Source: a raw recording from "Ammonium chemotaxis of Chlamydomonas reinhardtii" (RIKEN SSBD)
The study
The authors place swimming green algae in ammonium-free liquid about 2 mm deep in a 100 mm dish, between an agarose block with 21 mM NH4Cl and one with none, so a gradient develops by diffusion. Wild types, motility, phototaxis and ammonium-transport mutants and AGG1 transgenic lines were photographed.

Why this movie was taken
It is one of three similar series archived as the ammonium-transporter mutant amt4- (CC-4042). Colour photos from above show four dishes (2 by 2), each with blocks at top and bottom. Strain and treatment of each dish, and which block holds ammonium, are unmarked. The published protocol uses 10^6 cells/ml and even white light. Green is the algae's own pigment and reflects local cell density, from movement or division; single cells are not resolved. Frames 1, 2, 4, 5 and 9 are at 0.0 (setup), 3.0, 7.7, 11.5 and 25.4 h; the others are black (no photo). About 240 µm/pixel, estimated. Dishes were cropped, centred and rescaled, so small shifts remain; exposure, tint and glare vary.

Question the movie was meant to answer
Does the distribution of cells relative to the two blocks change over about a day in each dish, and if so, when and where?

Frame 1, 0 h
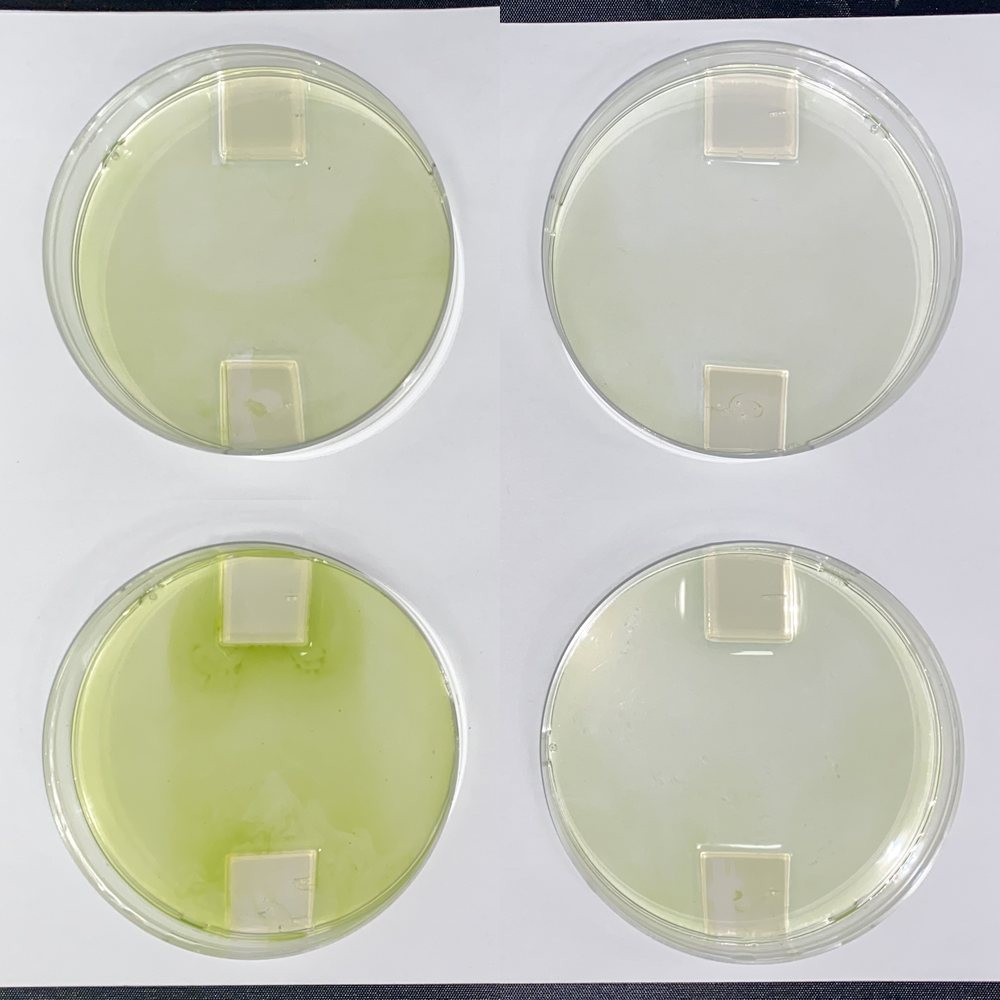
Each dish holds a shallow suspension of *Chlamydomonas reinhardtii*, a single-celled alga that pulls itself through water with two beating flagella, typically at around 100 µm per second. Chlorophyll makes the contrast, so denser green means more cells through the depth of the liquid. Ammonium is a preferred nitrogen source, taken up by AMT-family transporters. As it leaks from one agarose block, most of it should diffuse only millimetres in hours and a centimetre or two in a day. A cell swimming straight could cross the dish in about 20 minutes, but unbiased cells wander: at a reported diffusivity of 3.9 × 10^-4 cm²/s (PMC5471259) they spread only about 3 cm in 3 h and need more than a day to cross. The experiment asks whether cells bias their swimming along the gradient, and whether losing AMT4, one of eight such transporters (PMC11353525), impairs this.

At setup the populations are already unequal. The lower-left dish is the densest, the upper-left is intermediate and patchy, and the two right-hand dishes are so dilute that small shifts will be hard to detect. In the lower-left dish, cells are concentrated around the upper block, with wispy clumps at its corners, and less strongly beside the lower block. Because both blocks have green beside them and little time should have passed, pouring and block placement probably contributed; early attraction or light-driven swimming cannot be excluded. This uneven start is therefore the baseline, not evidence of chemotaxis.

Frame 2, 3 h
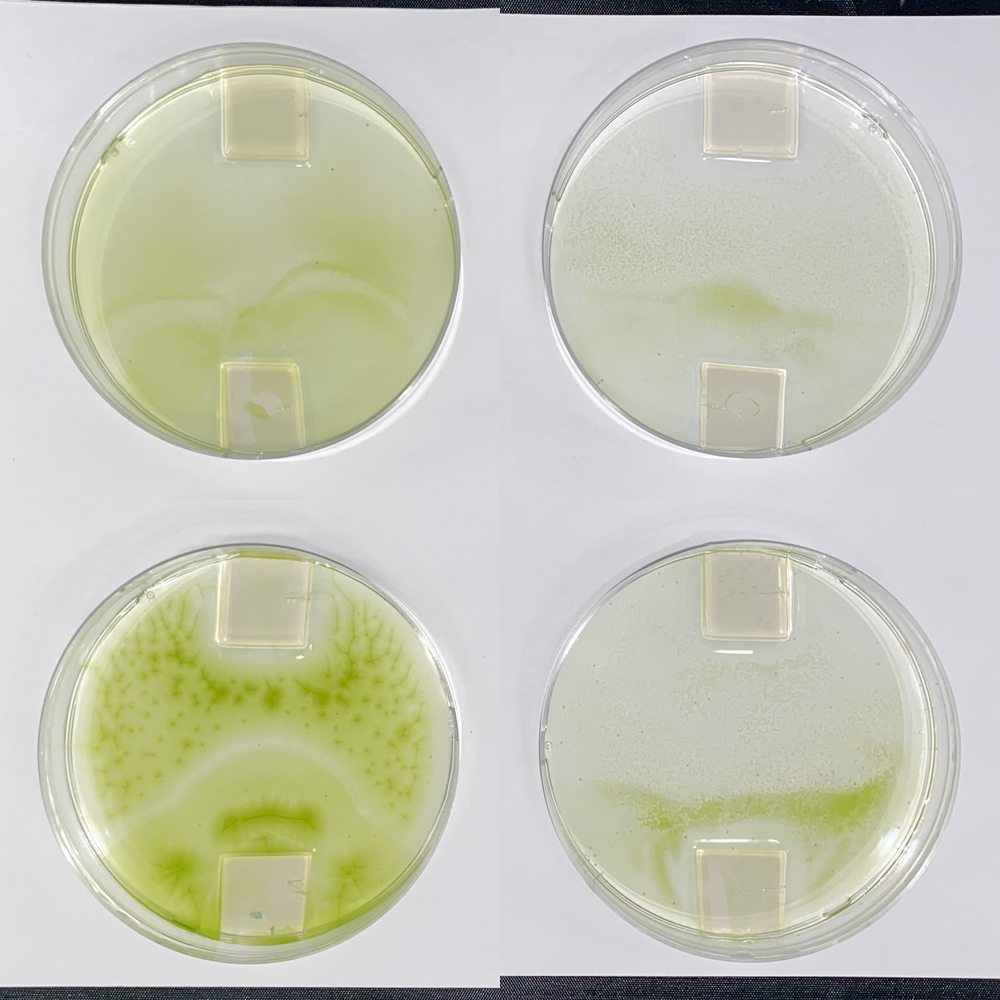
By 3 h the cells have redistributed within the dishes, too fast for division to be the main cause, but the lower-left population has made no net move toward either block: each half of that dish still holds about half of its pigment. Its early crowd has left a clear margin and now lies about 9 mm in front of the upper block, broken into dots and threads. Nearer the lower block, cells form a dense band 8 to 9 mm in front of it, with patches flanking it and thinner cells filling the space behind. A depleted arc about 27 mm out is what inward recruitment would leave, so the lower block may hold the ammonium. Pure diffusion would bring at most sub-micromolar traces that far by now, so wandering cells recruited closer in, or flow, probably helped empty the arc. The band's set-back from the block suggests a preferred concentration or local flow.

Beyond the arc, the dots and branching threads look like bioconvection: upward-swimming cells crowd the surface, then sink in plumes, which requires active swimming.

The right-hand populations do shift, with about two-thirds of their pigment now in the lower half. The lower-right cells form a band near the lower block and the upper-right cells a smaller patch, both amid speckling that may be settled or clumped cells. The upper-left dish shows only pale arcs and weak bias. Directional light could contribute, but block-centred arcs favour a chemical cue.

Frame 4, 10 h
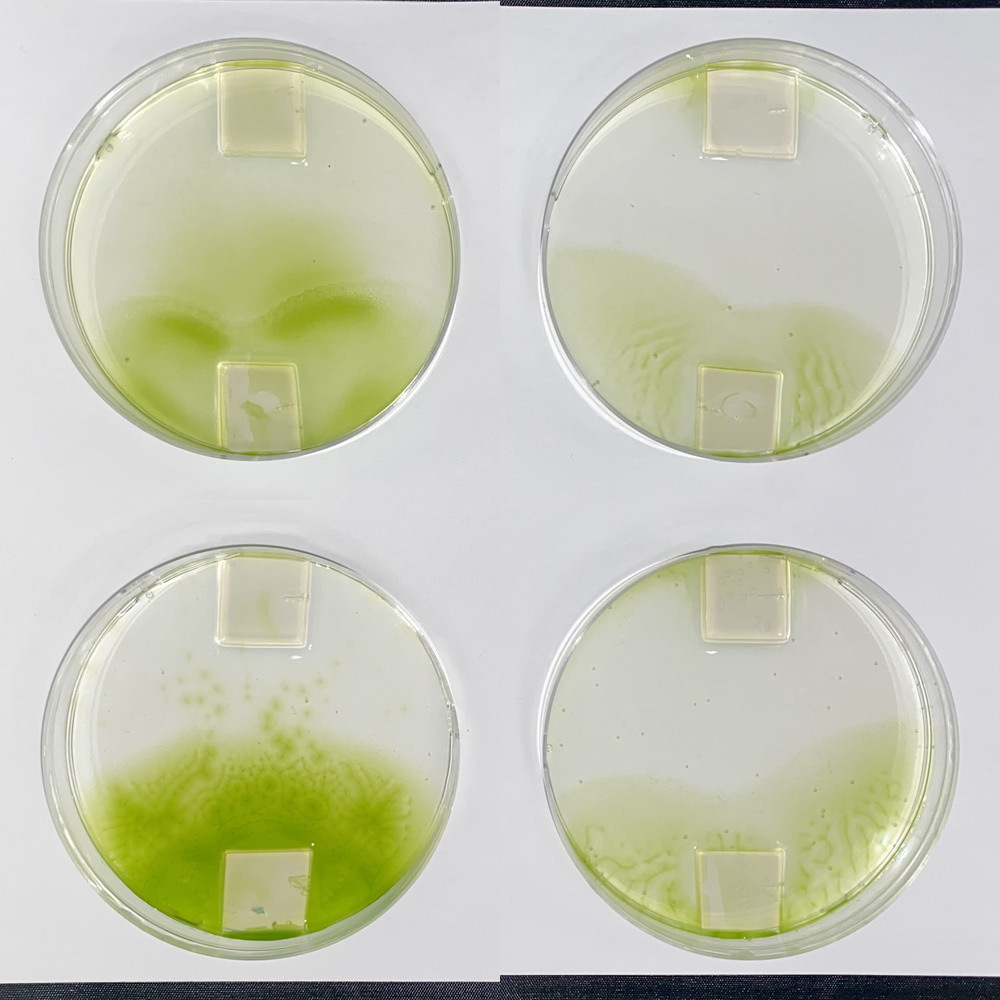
By this photo, taken at 7.7 h according to the record (not 10 h), the cells in all four dishes have moved toward the lower block, whose half now holds roughly four-fifths or more of each dish's pigment. The far halves have thinned as the lower ones filled, so swimming explains this better than division.

In the lower-left dish, recruitment is strongest, from an even split at 3 h to more than nine-tenths in the lower half. The depleted arc has filled, and a dense crowd extends about 25 mm from the block with only scattered plumes beyond it. The crowd is now dense up to the block's edges, so the earlier band set back from it was probably transient rather than held at a fixed preferred concentration. Fine cellular patterning within the crowd suggests continuing bioconvection.

The upper-left population now forms two dense crescents just inside its former pale arcs, with a haze of cells still reaching about 30 mm ahead of the block. The right-hand cells have left their speckled zones, so they were not permanently settled, and form rippled lobes flanking the block. These lobes may reflect local flow shaping the gradient. Groups of right-hand cells beside the upper blocks, and the direction shared by all dishes, leave room for wall or light effects.

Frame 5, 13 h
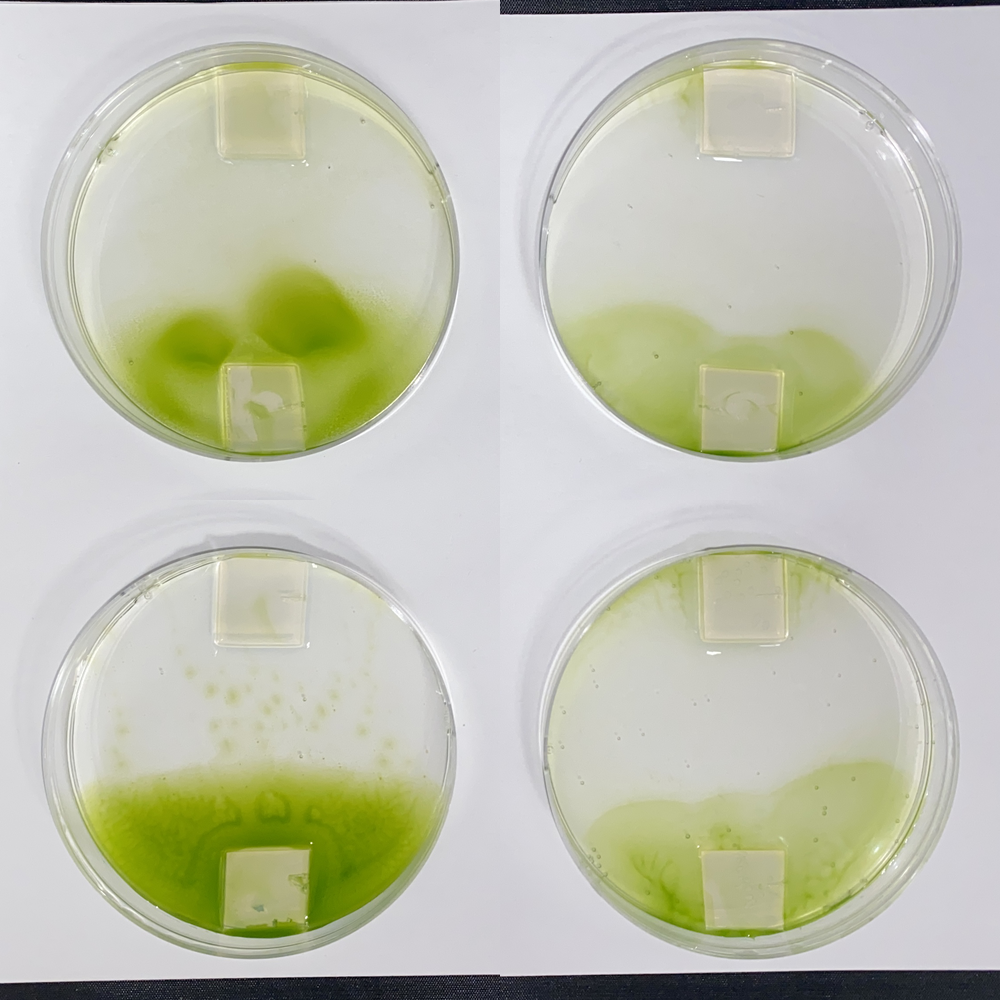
The cells in all four dishes keep gathering toward the lower block in this photo, taken at 11.5 h by the record. The upper-right crowd's outer edge retreats about 3 to 10 mm toward the block as its interior becomes denser. The lower-right crowd draws in less, by several millimetres on its flanks and hardly at all in front of the block, but it too becomes denser inside. This inward shift indicates swimming, although some division could add cells.

The upper-right lobes now join across the block's front and lose their ripples, so bioconvection has probably weakened there. The lower-right cells also lose most ripples, but retain branching threads. In the lower-left dish, the crowd's edge sharpens and draws in to about 19 mm out, and fine patterning partly gives way to looping bands around the block. Dense cells may be consuming ammonium and steepening its gradient; salt-driven flow could also shape these boundaries.

The upper-left cells ahead of the crescents have largely joined two dense lobes, still leaving a pale wedge before the block. Right-hand cells persist beside both upper blocks, in thread-like streaks in the lower-right dish, so attraction is incomplete.

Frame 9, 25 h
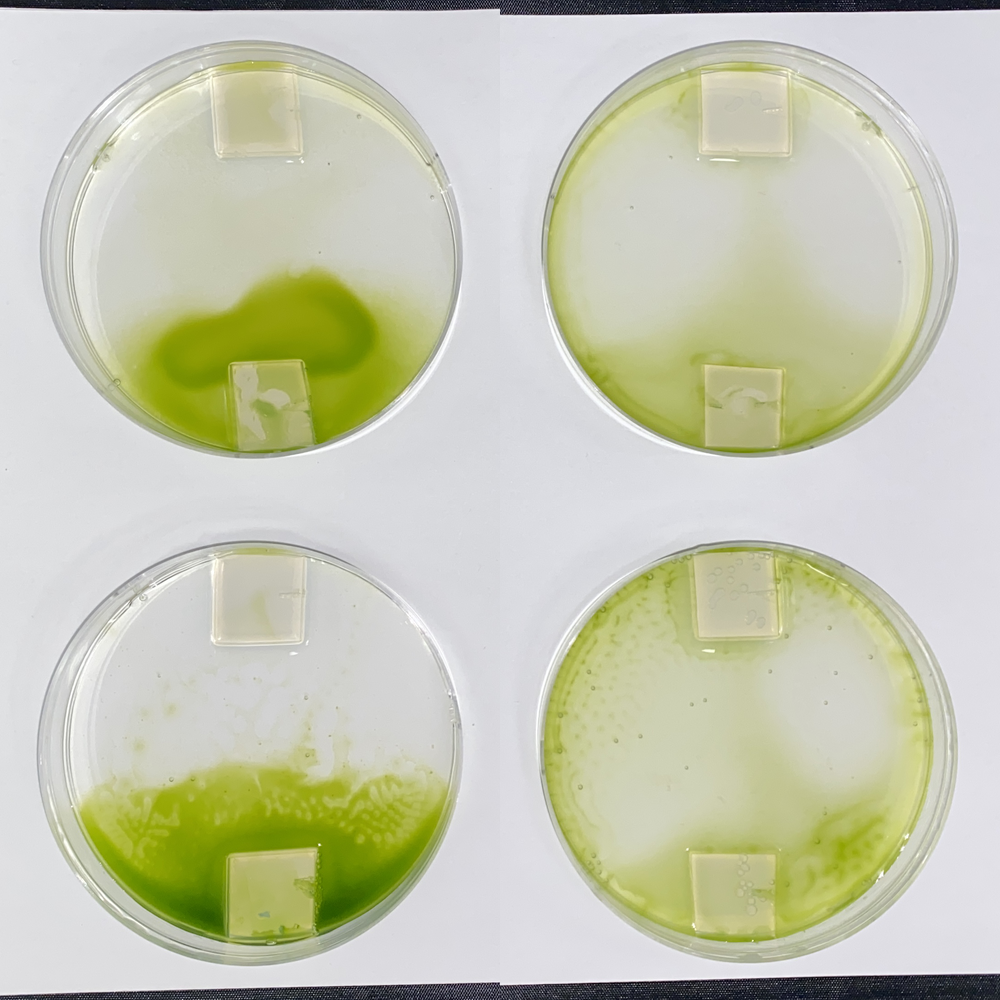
By this photo, taken at 25.4 h by the record, the populations have diverged: the left-hand cells remain gathered around the lower block, while some right-hand cells have spread back through their dishes. The spread is partial, because the lower half still holds about three-quarters of the pigment in the upper-right dish and about 70% in the lower-right. The upper-right cells now line the wall and extend a tongue toward the upper block. The lower-right cells line the wall too, with speckles and streaks that suggest renewed bioconvection, so many probably still swim. Several lobes thin as these regions fill, which points to redistribution, but division may have supplied part of the new growth along the walls.

Attraction there has probably weakened, through convective mixing of the gradient, nitrogen-fed cells losing sensitivity, or the circadian control of ammonium chemotaxis known from other work. Nitrogen-starved cells in light can also become gametes, which are not attracted by ammonium (PMC4844308). Diffusion alone should not yet have evened out the ammonium.

The upper-left lobes have fused across the wedge into a dense-rimmed band, and the lower-left cells are densest beside the block and along the adjoining wall, with pale gaps patterning the outer crowd. These denser populations may sustain a gradient by consuming ammonium, although unmarked strain or treatment differences could explain the contrast.

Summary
*Chlamydomonas* cells swim with two flagella. Straight swimmers could cross a dish in tens of minutes, but unbiased ones wander and need more than a day, while ammonium spreads slowly from its block. Cells that bias their swimming up this gradient should accumulate near the source. At 0 h the four populations were unequal, and the lower-left cells were densest by the upper block. By 3.0 h that crowd had moved about 9 mm off the block and formed plumes, and other cells formed a band before the lower block, but the dish's pigment was still split evenly between its halves. The right-hand cells had begun to shift, forming bands or patches near the lower block, while the upper-left cells responded weakly. By 7.7 h all four populations strongly favoured the lower half, and by 11.5 h their crowds were mostly denser and more compact, though some right-hand cells stayed by the upper blocks. By 25.4 h the left-hand cells remained gathered, whereas some right-hand cells had spread along the walls and toward the upper block, leaving about 70 to 77% of the pigment in the lower half. Swimming explains the emptied regions; division, convection and possibly ammonium uptake probably shaped the later patterns.

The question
The movie answers this partly. Cell distribution clearly changes in every dish: a net shift toward the lower block from 3.0 h on the right (weak in the upper-left dish, absent in the lower-left), strong everywhere at 7.7 and 11.5 h, then persisting on the left but partly reversing on the right by 25.4 h. The 0 h frame shows that this was not the starting pattern. Chemotaxis toward ammonium is the likeliest cause, but the ammonium block is unmarked. All dishes here, and all eight in the two companion series, gather the same way, so light remains possible, although phototaxis mutants are reported to perform ammonium chemotaxis normally (PMC11621555). If these cells are amt4-, AMT4 is not essential for gathering, in line with reported normal chemotaxis of vegetative cells lacking it (PMC11621555). Impairment cannot be judged here without strain labels and matched densities. The 11.5–25.4 h gap hides when dispersal began.

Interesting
1. The right-hand cells partly disperse by 25.4 h while the left-hand cells stay. Low density is not a sufficient explanation: in the companion series, a similarly dilute dish stays gathered at 24.3 h while a much denser one partly spreads. Gradient mixing, nitrogen-fed or clock-regulated cells, or a turn to gametes, which ignore ammonium (PMC4844308), could explain it. The divergence is clear; its cause is uncertain. Match starting densities, measure ammonium, test mating ability, and add fresh blocks at several circadian times.

2. At 3.0 h the lower-left cells form many plumes beyond a depleted arc but a mostly smoother layer inside it. By 7.7 h patterning lies inside the crowd, and in one companion dish plumes fill the crowd nearest the lower block at 5.6 h, so nearness to that block does not simply suppress them. Local density, upward orientation or salt-driven flow may set where convection starts. I am moderately confident that this is bioconvection. Film it from the side and track cells in uniform ammonium, with immotile mutants and ammonium-free salt blocks as controls.

3. By 25.4 h the upper-left cells form a dense-rimmed band with a paler interior. Cells may hold a preferred concentration, or consume ammonium and follow the edge they create. Confidence is low. Map ammonium across the band and compare uptake-deficient cells with methylammonium, a poorly metabolised analogue, if it attracts them.

